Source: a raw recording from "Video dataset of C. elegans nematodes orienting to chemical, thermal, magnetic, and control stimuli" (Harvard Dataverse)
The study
The authors film groups of wild-type (N2) day-1 adult worms on agar in chemical, thermal or magnetic stimulus assays and matching controls, to compare their movement strategies. Nominally 20-30 worms start together in a droplet at the centre of a 10 cm square of agar.

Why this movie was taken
It is one of many assays, one movie each, and a control for the magnetic assays: coils cancel the Earth's magnetic field in the arena. Single greyscale USB-microscope view, no fluorescent marker; worms are small bright curves. Only the central ~36 mm is seen (roughly 56 µm/pixel, inferred). 360 frames, 5 s apart, about 30 min (inferred; no clock). Worms can crawl away only once the droplet is absorbed, at an unrecorded time. Undulations are not resolved, clumped worms merge, and worms may leave or re-enter the view. Background subtraction dims static objects, including worms that stay put, and leaves dark halos around clumps. The fixed dark cross, dark spot and faint rings are taken to be plate features, reflections or pen marks. Assays were randomly rotated, so image directions carry no known meaning.

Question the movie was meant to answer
With the magnetic field cancelled, whether, when and in which directions do the worms move from the starting point?

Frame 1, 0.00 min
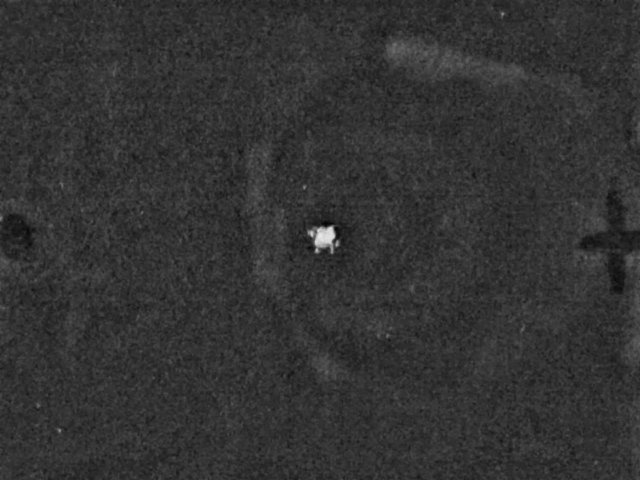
The system is a group of young adult *C. elegans*, each about 1 mm long, placed together on bare agar. A worm crawls by passing alternating dorsal and ventral bends along its body wall muscles, driven by motor neurons. Command interneurons switch it between forward runs, reversals and sharp turns, and sensory neurons in the head bias those choices. Without a cue, turning should leave the group with no common bearing, though in other work many single worms off food still held a heading of their own for tens of minutes [PMC3818405]. In other work, worms have been reported to orient to Earth-strength fields through the AFD sensory neurons [PMC4525075], though that claim is disputed [PMC5898907]. Here coils cancel the field, so the assay probes how the worms spread when that possible cue is removed.

At the start the worms are still gathered at the release point, merged into one dense mass about 1.5 mm across, little more than a body length, so individuals cannot be counted. Short projections at its margin are probably heads, tails or whole worms at the edge of the group. No clear worm lies out on the open agar; the few faint specks are too small to identify. Surface tension in the droplet is probably still holding the group, but one frame cannot show whether liquid remains or whether the worms are moving, and no direction of travel exists yet.

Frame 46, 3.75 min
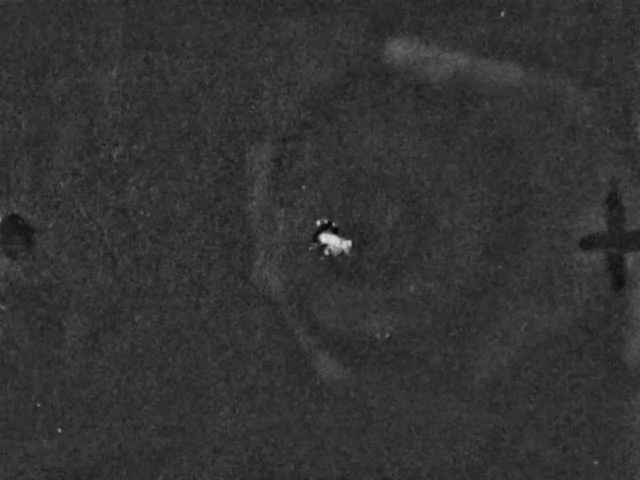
The worms are alive and moving, but still confined to the release point. The group's outline keeps changing: projections appear and retract, and a worm-width one reaches out at about 3.2 min and no longer stands out half a minute later. In other work, adults crawl on agar at roughly 0.1-0.3 mm/s, so a free worm could have crossed much of the view by now. None has clearly done so, which suggests that a film of liquid still holds them by surface tension, with bodies bending against one another but gaining little traction.

The largest change comes last. By 3.75 min the mass has stretched to nearly 2 mm and shifted to one side, leaving small pieces about a millimetre away across the vacated area, probably single worms or parts of worms. The group may be starting to loosen as the agar absorbs the drop, though shrinking liquid could also be dragging bodies passively. A shift of about half a body length is not yet a travel direction.

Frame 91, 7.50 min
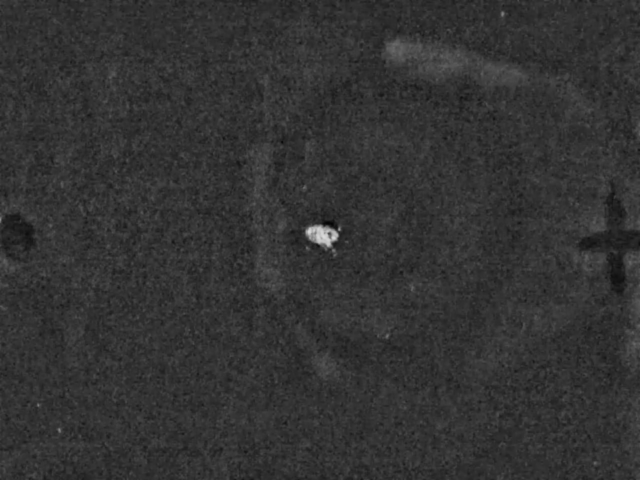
The worms are still active but have not dispersed; the loosening suggested at 3.75 min did not become an escape. The group changes from a three-armed shape at 5.0 min to a compact oval by 6.8 min. At 7.5 min it is still less than 2 mm long, with a gap and curved bands that probably reflect bodies coiled side by side. Its centre has moved back by almost a millimetre, so the earlier shift was not lasting travel.

One worm does break free, but only briefly. It stretches out from the margin at about 5.4-5.5 min, lies clear by 5.58 min and is nearly 3 mm from the group at 5.67 min. If successive positions are one animal, it then arcs round at up to about 0.35 mm/s and is back in contact on another side by 5.92 min. It therefore has traction on the agar, and the liquid's hold is weaker or patchier than I suggested; what brings it back could be its own turning as well as capillary pull at the margin. A body briefly clear on a further side at 6.08 min may be the same worm. Residual surface tension probably still draws most bodies together; mutual contact may also delay them. No direction of dispersal has emerged with the field cancelled.

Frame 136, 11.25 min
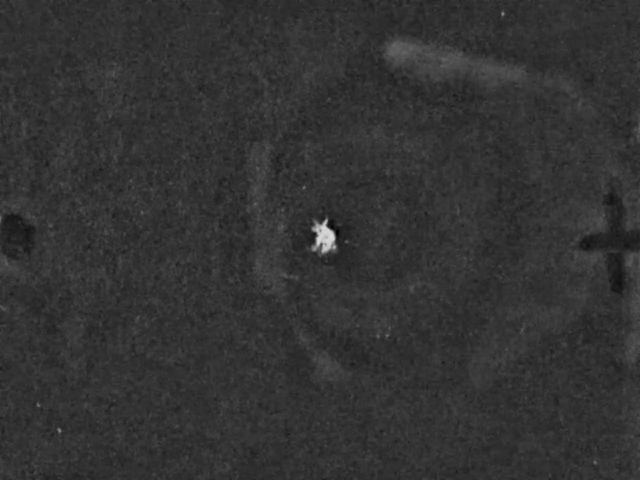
One worm now makes the longest excursion so far and then returns, while the rest stay at the release point. A faint curve less than 2 mm from the group at 8.75 min is probably this animal; it crawls out at about 0.2 mm/s and is nearly 6 mm away by 9.1 min. It has traction there, so the liquid's hold does not extend that far.

For almost a minute it shuttles back and forth about 5.5-7.5 mm out, as repeated reversals or sharp turns would produce. Just after 10.0 min it heads back at about 0.2 mm/s and reaches the group's margin by about 10.4 min. So it left and came home by crawling; liquid cannot have pulled it back over that distance. The turn could be chance local search, or a response to moisture or to chemical traces of the others.

Other worms leave the margin and rejoin it: two roughly worm-length strands extend from the opposite side at 10.67 min and are gone by 11.25 min, and another body lies free nearly 3 mm out from 11.17 min. Residual liquid and contact probably still retain most animals. With the field cancelled, these excursions end in returns, so they give no direction of dispersal.

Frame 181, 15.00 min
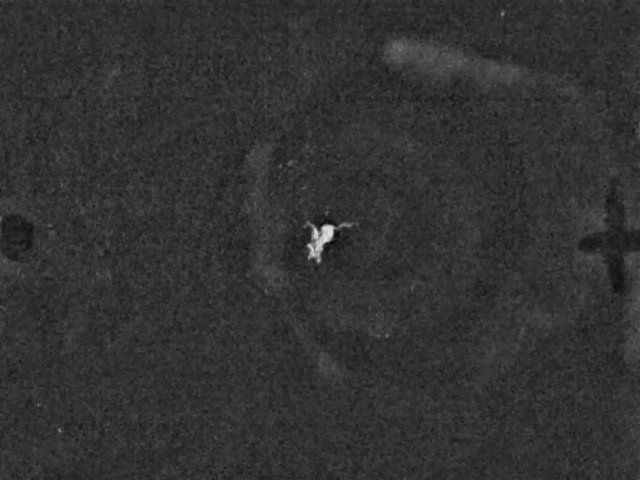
The worms are packed more loosely than before, and by the end of this interval one is well clear of the group and still travelling. At 11.25 min they form a knot about 2 mm long. By 12.5 min they spread over nearly 3 mm, with gaps between bodies, and the outline then keeps rearranging around the same place. Probably the liquid film is thinning, so bodies separate more easily while capillary bridges still pull many back. Active social clumping is a weaker explanation, because in other work N2 worms are largely solitary, owing to their high-activity NPR-1 receptor.

One worm about 2.5 mm from the group at 13.75 min does not fade: it curves round the group about 3 mm out and is back at its margin by about 14.3 min. From 14.5 min another leaves a different side, swings through a half-turn about 5-6 mm out and at 15.0 min is about 4.5 mm away, faint because a worm lying along the line from cross to dark spot reflects little light. A third emerges and rejoins between about 14.5 and 15.0 min. Two slender strands, each about a body length, reach out on opposite flanks at 15.0 min, probably worms bending largely clear of the mass. With the field cancelled, these attempts share no direction.

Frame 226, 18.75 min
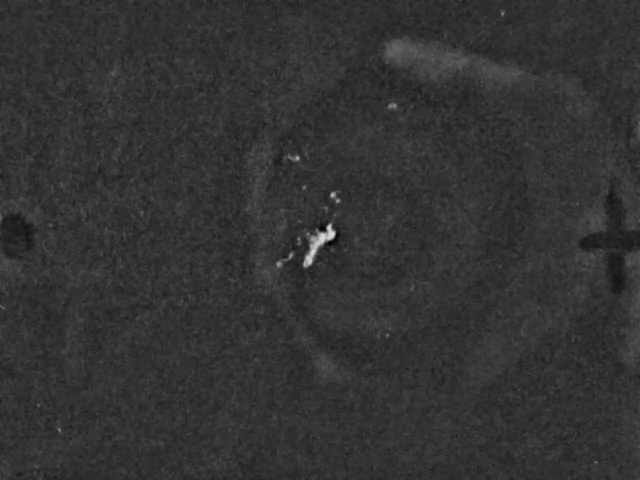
Dispersal is now beginning: single worms are breaking away and gaining traction, although most bodies remain in a core about 3 mm long. The worm already 4.5 mm out at 15.0 min does not come back. If successive positions are one animal, it runs steadily outward, about 7 mm away at 15.25 min and nearly 13 mm at 15.67 min, at about 0.25 mm/s, and leaves the view at about 15.9 min. It is the first lasting departure, at ordinary crawling speed.

The core opens into separate bent strands from 16.25 min. By 17.5 min worm-sized bodies lie clear on different flanks, and at 18.75 min several are free, the farthest nearly 9 mm from the group. That one rounds the group's flank and turns about 6 mm out at 18.17 min before heading away again, so its net advance of about 0.09 mm/s since then understates its crawling. Another runs out to about 6 mm, turns, and hovers about 5 mm away. Several departures so close together fit a liquid film thin enough for undulating bodies to overcome its capillary pull.

More free worms now lie on one side, but others have emerged elsewhere, too few to show a preferred direction with the field cancelled.

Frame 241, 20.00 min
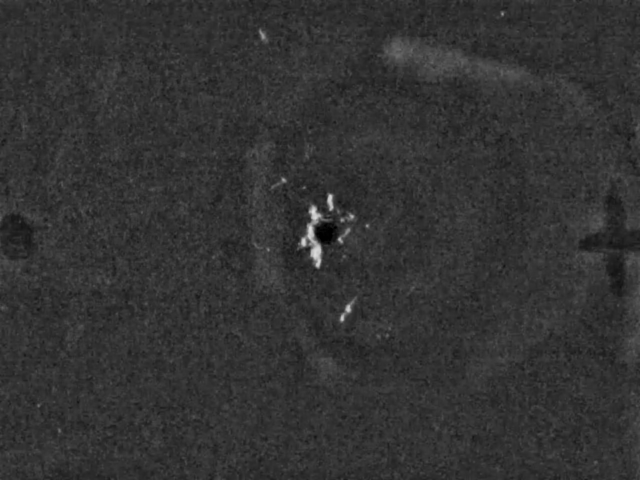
The group is breaking up: worms are vacating the release point and crawling freely, but several of the first to leave turn back. Bodies now ring a hole just over 1 mm wide, probably the negative imprint background subtraction leaves where the clump sat. Others still cling together beside it, so residual capillary bridges or contact probably persist.

One worm, if successive positions are the same animal, runs out on the flank away from the cross, curves through a wide loop, and by 20.0 min heads back to within 4 mm of the group at about 0.15-0.28 mm/s. The worm nearly 9 mm out at 18.75 min comes back to about 5 mm by 19.0 min, changes direction twice, and then probably is the one that crawls steadily outward at about 0.2 mm/s to nearly 12 mm. A third reaches almost 6 mm on another flank at 19.1 min and is back near the group within about 15 s. These normal speeds show that liquid no longer limits free worms. The loop probably reflects a sustained bias in dorsal-ventral bending, the sharper returns reversals or sharp turns; escapees clearly can return by crawling.

Further worms leave on the opposite flanks, including one about 4.5 mm out. With the field cancelled, departures scatter without a clear shared heading.

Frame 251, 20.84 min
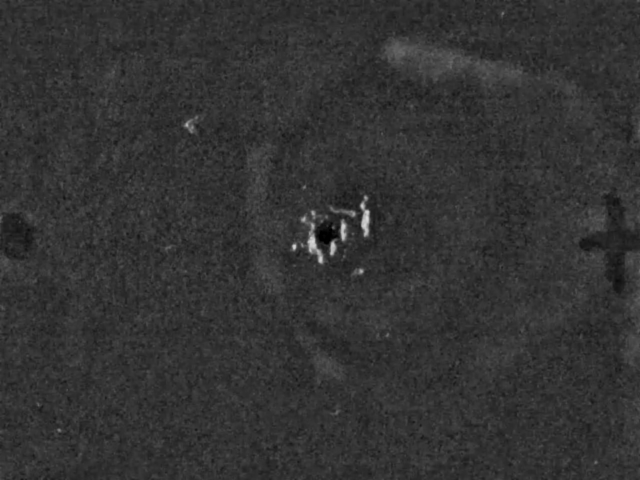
The remaining cluster is now coming apart around its whole margin, so most worms probably have enough traction to crawl. Bodies that hugged one side of the vacated spot now lie as separate strands all around it. Several have moved onto the previously less-used flank, where an elongated pair, probably two aligned worms, lies about 2 mm out. Some still touch, so residual contact or capillary bridges may persist.

The worm that looped back toward the group did not rejoin it. If successive positions are one animal, it runs past and swings through nearly half a turn at about 0.23-0.3 mm/s, ending about 10 mm away. This smooth arc without an evident stop fits a dorsal-ventral bending bias better than a reversal and sharp turn. The worm nearly 12 mm out reaches the view's edge by 20.17 min and probably leaves. Another travels outward on a different flank at roughly 0.2 mm/s.

With the field cancelled, worms curve and depart on different flanks without a clear shared heading.

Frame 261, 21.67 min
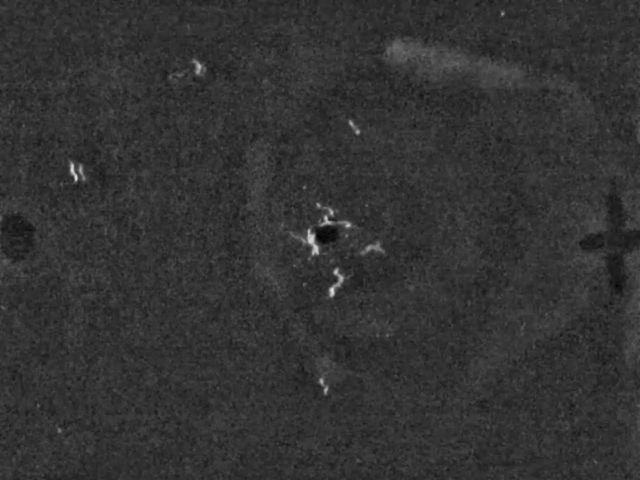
The worms are now mostly free crawlers, and the remaining cluster is shedding bodies one at a time. The aligned pair beside the vacated spot separates by 21.5 min, and one worm runs out to about 6 mm at roughly 0.24 mm/s. The remaining bodies are bent, branching strands, with the densest group still hugging one side of the spot, so contact or capillary bridges probably hold only a few animals.

Away from the group, turning shapes travel more than any steady heading. If successive positions are one animal, the looping worm completes a circle about 5 mm across in under a minute at about 0.2-0.35 mm/s, turning in the same sense as in its first loop, which strengthens the case for a sustained dorsal-ventral bending bias. One worm slows, resumes, then doubles back between 15 and 16 mm out, probably by a reversal or sharp turn. Another wanders locally about 9-10 mm out. A worm also enters from the view's edge at about 0.24 mm/s, so at least one off-view worm comes back.

With the field cancelled, distant worms occupy several flanks, though few are toward the cross; numbers are too small to infer a preference.

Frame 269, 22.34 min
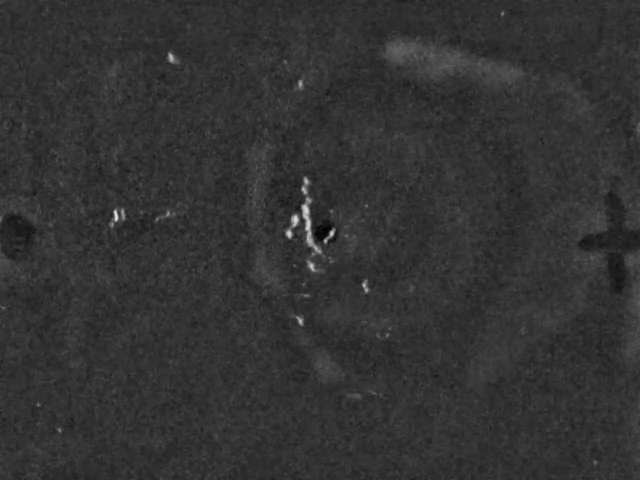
The last cluster has opened into a loose chain of bodies, so little now seems to hold the worms except contact or thin capillary bridges. A string of bodies about 4 mm long flanks the vacated spot, and one worm lies across it. An arm of several bodies spreads outward by 22.09 min but is no longer extended by 22.25 min; these worms probably turned back rather than left. One worm does depart, reaching about 8.5 mm from the spot at roughly 0.18 mm/s, while another that left earlier on the same flank turns about 10 mm out.

Farther out, the animal that doubled back between 15 and 16 mm runs about 6 mm at 0.3 mm/s, slows near 22.0-22.1 min, then returns along a nearby path at a similar speed. This brief slowing and tight reversal of heading fits a sharp turn better than a wide bending-bias arc, although posture is unresolved. Another worm veers gradually through roughly a right angle without slowing much.

With the field cancelled, free worms lie mostly on the side away from the cross, but they keep changing heading, so position does not show directed travel.

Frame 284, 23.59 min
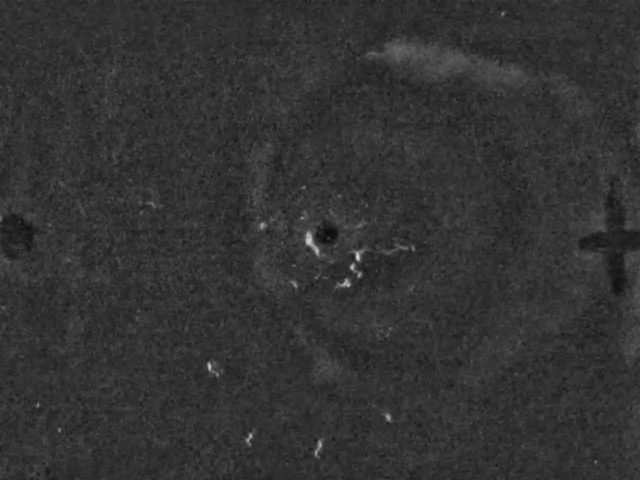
The last cluster breaks up during this interval, leaving one short strand against the vacated spot and several separate bodies that keep moving within about 3 mm of it. The chain stretches beyond 6 mm by 22.5 min, then splits into separate worms by 22.75 min. So contact and any residual liquid now hold few animals. Worms crawl across the vacated spot itself, at 23.17 and 23.34 min for example, so nothing traps them there now. The strand, about 1.5 mm long, stays put; those worms may be less active or still touching.

The worm about 8.5 mm out at 22.34 min keeps going and leaves the view at about 22.8 min. The other worm on that flank, about 10 mm out, curves back at about 0.17-0.23 mm/s, slows about 4 mm from the spot near 23.34 min, and at 23.59 min is a faint mark about 3 mm away, dim because of how it lies to the light rather than because it has stopped.

From about 23.0 min, several worms move onto the little-used flank facing the cross. On a neighbouring flank worms crawl at 0.18-0.24 mm/s, and four bodies now lie about 10-12 mm out. At least one of them did not come straight from the group but made a wide circuit there. With the field cancelled, this grouping therefore does not establish a preferred heading.

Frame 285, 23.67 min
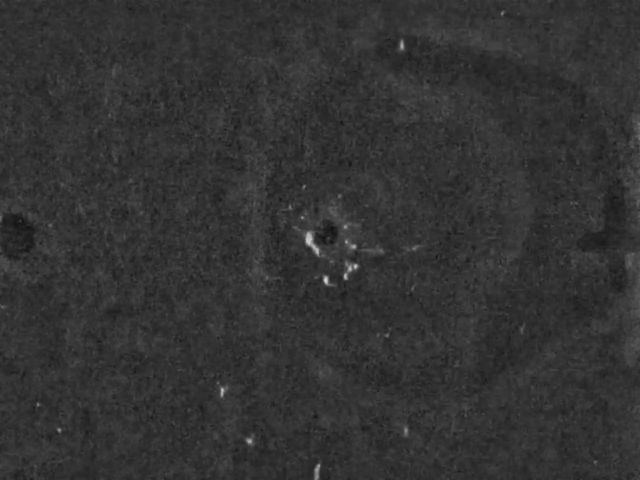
The outer worms are crawling at full speed, while those near the release point mostly rearrange. Of the four bodies 10-12 mm out, three advance 1.2-1.4 mm in 5 s, or 0.24-0.28 mm/s, and one reaches the view's edge. That speed over bare agar fits sustained runs with normal traction. The fourth barely moves, probably pausing, reversing or turning in place. The three moving worms travel outward, but their headings differ by roughly 55°, so a shared flank is not a shared heading. With the field cancelled, this still looks like individual spread.

Near the vacated spot, bodies on the side toward the cross change arrangement, some lying nearer the spot, so local turning or return probably accompanies departure. The faint, worm-length strands on that side are probably worms lying along the axis that reflects little light; one moves on by almost a millimetre, so it is crawling. The 1.5 mm strand beside the spot holds its shape, consistent with inactive or still-touching worms, though 5 s cannot distinguish them.

A worm now stands out about 11.5 mm away on the opposite flank. It is not a sudden arrival: a faint worm was already crossing that flank about 10.5 mm out 5 s earlier, entering a patch of glare that then disappears, and the brighter body is most likely the same animal turned to face the light differently.

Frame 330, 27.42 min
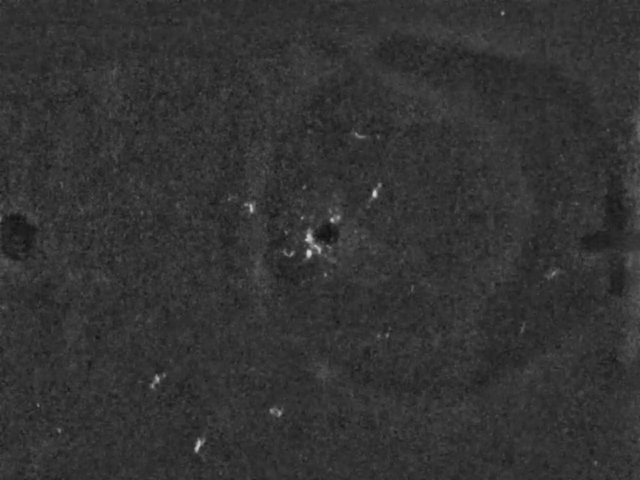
The worms are still spreading as individuals, but outward travel often ends in return, so they do not simply empty the release point. Several bodies remain within about 3 mm of it throughout, gathering on both sides at 25.5 min and along one margin by 26.84 min. Lingering, contact or local turning and returns could all contribute. In other work, worms off food first search locally with frequent reorientations, though only about half of individuals show a clear switch to wider search [PMC12310198]; residual moisture or chemical traces may also contribute.

Two worms make wide circuits on the side toward the cross, about 12-14 mm out at their farthest, and are back within about 5 mm of the release point by about 26.5 min. Their paths pass close to each other near 25.3 min, so they could be exchanged, but both come back. Another starts from near the release point before this interval, passes the opposite dark mark at about 24.0 min, reaches almost 19 mm at 25.0 min and leaves the view at about 25.4 min; its doubled outline is probably one worm and its reflection. A second worm on that flank turns about 15 mm out and stays in view. Later one worm, if matched correctly, runs from about 5 to 13 mm toward the cross after 26.84 min, at about 0.21 mm/s.

With the field cancelled, occupied flanks keep changing; three worms lie 10-14 mm out on one at the end, but no shared heading is evident.

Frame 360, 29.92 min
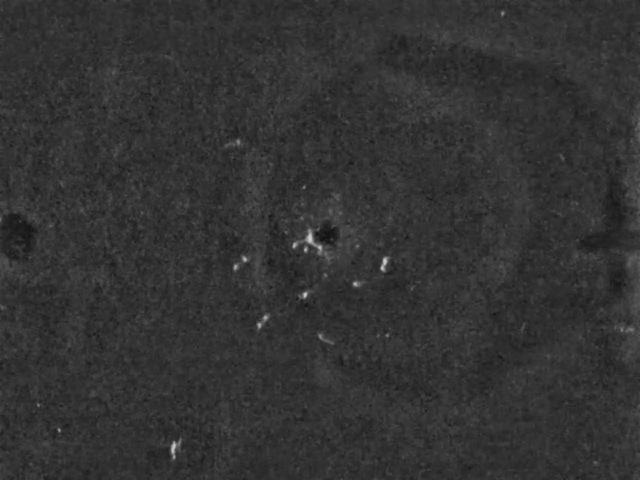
The worms finish as independent crawlers that mix outward runs with long returns. If successive positions are correctly matched, the worm that ran toward the cross turns almost 16 mm out and crawls back to about 3-4 mm from the release point by about 29.3 min, at about 0.23 mm/s. One of two worms 12-15 mm out on a flank away from the cross also returns, to about 5 mm by 29.9 min. Others keep going: one slows about 5 mm from the release point, then runs outward at roughly 0.2 mm/s and probably leaves the view after 28.67 min. Another travels over 20 mm at about 0.15 mm/s, first across the flank, then out beyond 17 mm, where it lies at the view's edge at 29.92 min. Several free worms then lie 3-7 mm out, at least some of them returners.

The L-shaped strand beside the vacated spot barely changes from 27.84 to 29.09 min, favouring inactive worms over continual rearrangement, though residue could contribute. A new arm by 29.92 min suggests a visitor or a roused worm.

With the field cancelled, worms do disperse, mainly after about 16-19 min, probably once the liquid thinned. Returns over 10 mm or more suggest that many paths are search rather than steady departure. Their headings show no evident shared direction, but off-view worms and uncertain identities prevent a firm test.

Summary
A *C. elegans* adult crawls by passing alternating dorsal and ventral bends along its body. Reversals, sharp turns and bending bias change its path. Here the worms began as one mass about 1.5 mm across. Until about 15 min the group kept changing shape at the release point, so the worms were active but mostly not travelling, probably because surface tension in residual liquid held them. Worms seen outside it at 5.67, 9.33 and 13.75 min were excursions that crawled back. The first lasting departure was a worm 4.5 mm out at 15.0 min, which left the view at about 15.9 min.

The group opened into strands from 16.25 min, and several worms were free by 18.75 min. By 20.0 min the original site was being vacated and bodies clung around it; by 23.59 min most of this cluster had split up. Free worms crawled at roughly 0.15-0.3 mm/s, mixing outward runs with loops, sharp turns and long returns: several went 10-16 mm out and came back to within about 5 mm. At 29.92 min one worm was at the view's edge almost 18 mm out and another about 14 mm out, others lay 3-7 mm out, and a few bodies remained beside the release point.

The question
The movie answers this partly. Whether: yes, worms disperse with the field cancelled (compare 0.00 and 11.25 min with 20.84 and 23.59 min), though many outward trips end in return. When: a first worm at 15-16 min, most after about 16-19 min. The droplet's absorption was not recorded, and in another cancelled-field assay of the same dataset worms were already free by about 4 min, so this delay cannot be read as a behavioural decision. Directions: no shared heading is evident. Until about 23.6 min no worm was seen more than about 5 mm out directly toward the cross, but later ones went 12-16 mm that way, and temporary groupings do not establish a preference. Few worms, uncertain identities and worms leaving the view prevent a firm test. So does the lighting: worms lying along the line from cross to dark spot appear about a third as bright, so travel along it is under-detected. A straight path would not itself reveal a cue, since in other work single worms without stimuli kept their own headings for tens of minutes [PMC3818405]. Without a matched field-on comparison, the movie cannot show what cancellation changed.

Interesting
1. One worm apparently circled twice in the same sense between about 19 and 21.5 min, including a loop about 5 mm across in under a minute. This could mean a sustained dorsal-ventral bending bias. I am moderately sure of the loops, less of their cause. High-resolution tracking of single worms, with posture and dorsal-ventral side identified, would test it.

2. A strand beside the release point stayed in place from about 23.6 min, barely changed from 27.84 to 29.09 min, then gained an arm. Some worms may be quiescent, injured or stuck, and later roused or visited. Confidence is low, because residue is possible. Raw video at higher magnification, followed by gentle touch, would distinguish these.

3. Worms came back to the release point both before and after dispersal: one from over 7 mm at about 10.4 min, several from 10-16 mm after 24 min, and some crawled across the vacated spot. This could be chance turning and local search off food, or attraction to moisture or chemical traces. I am fairly sure of the returns, but unsure of attraction. Worms released singly beside fresh droplet residue, plain buffer spots or clean agar could be compared for turning and return rates.

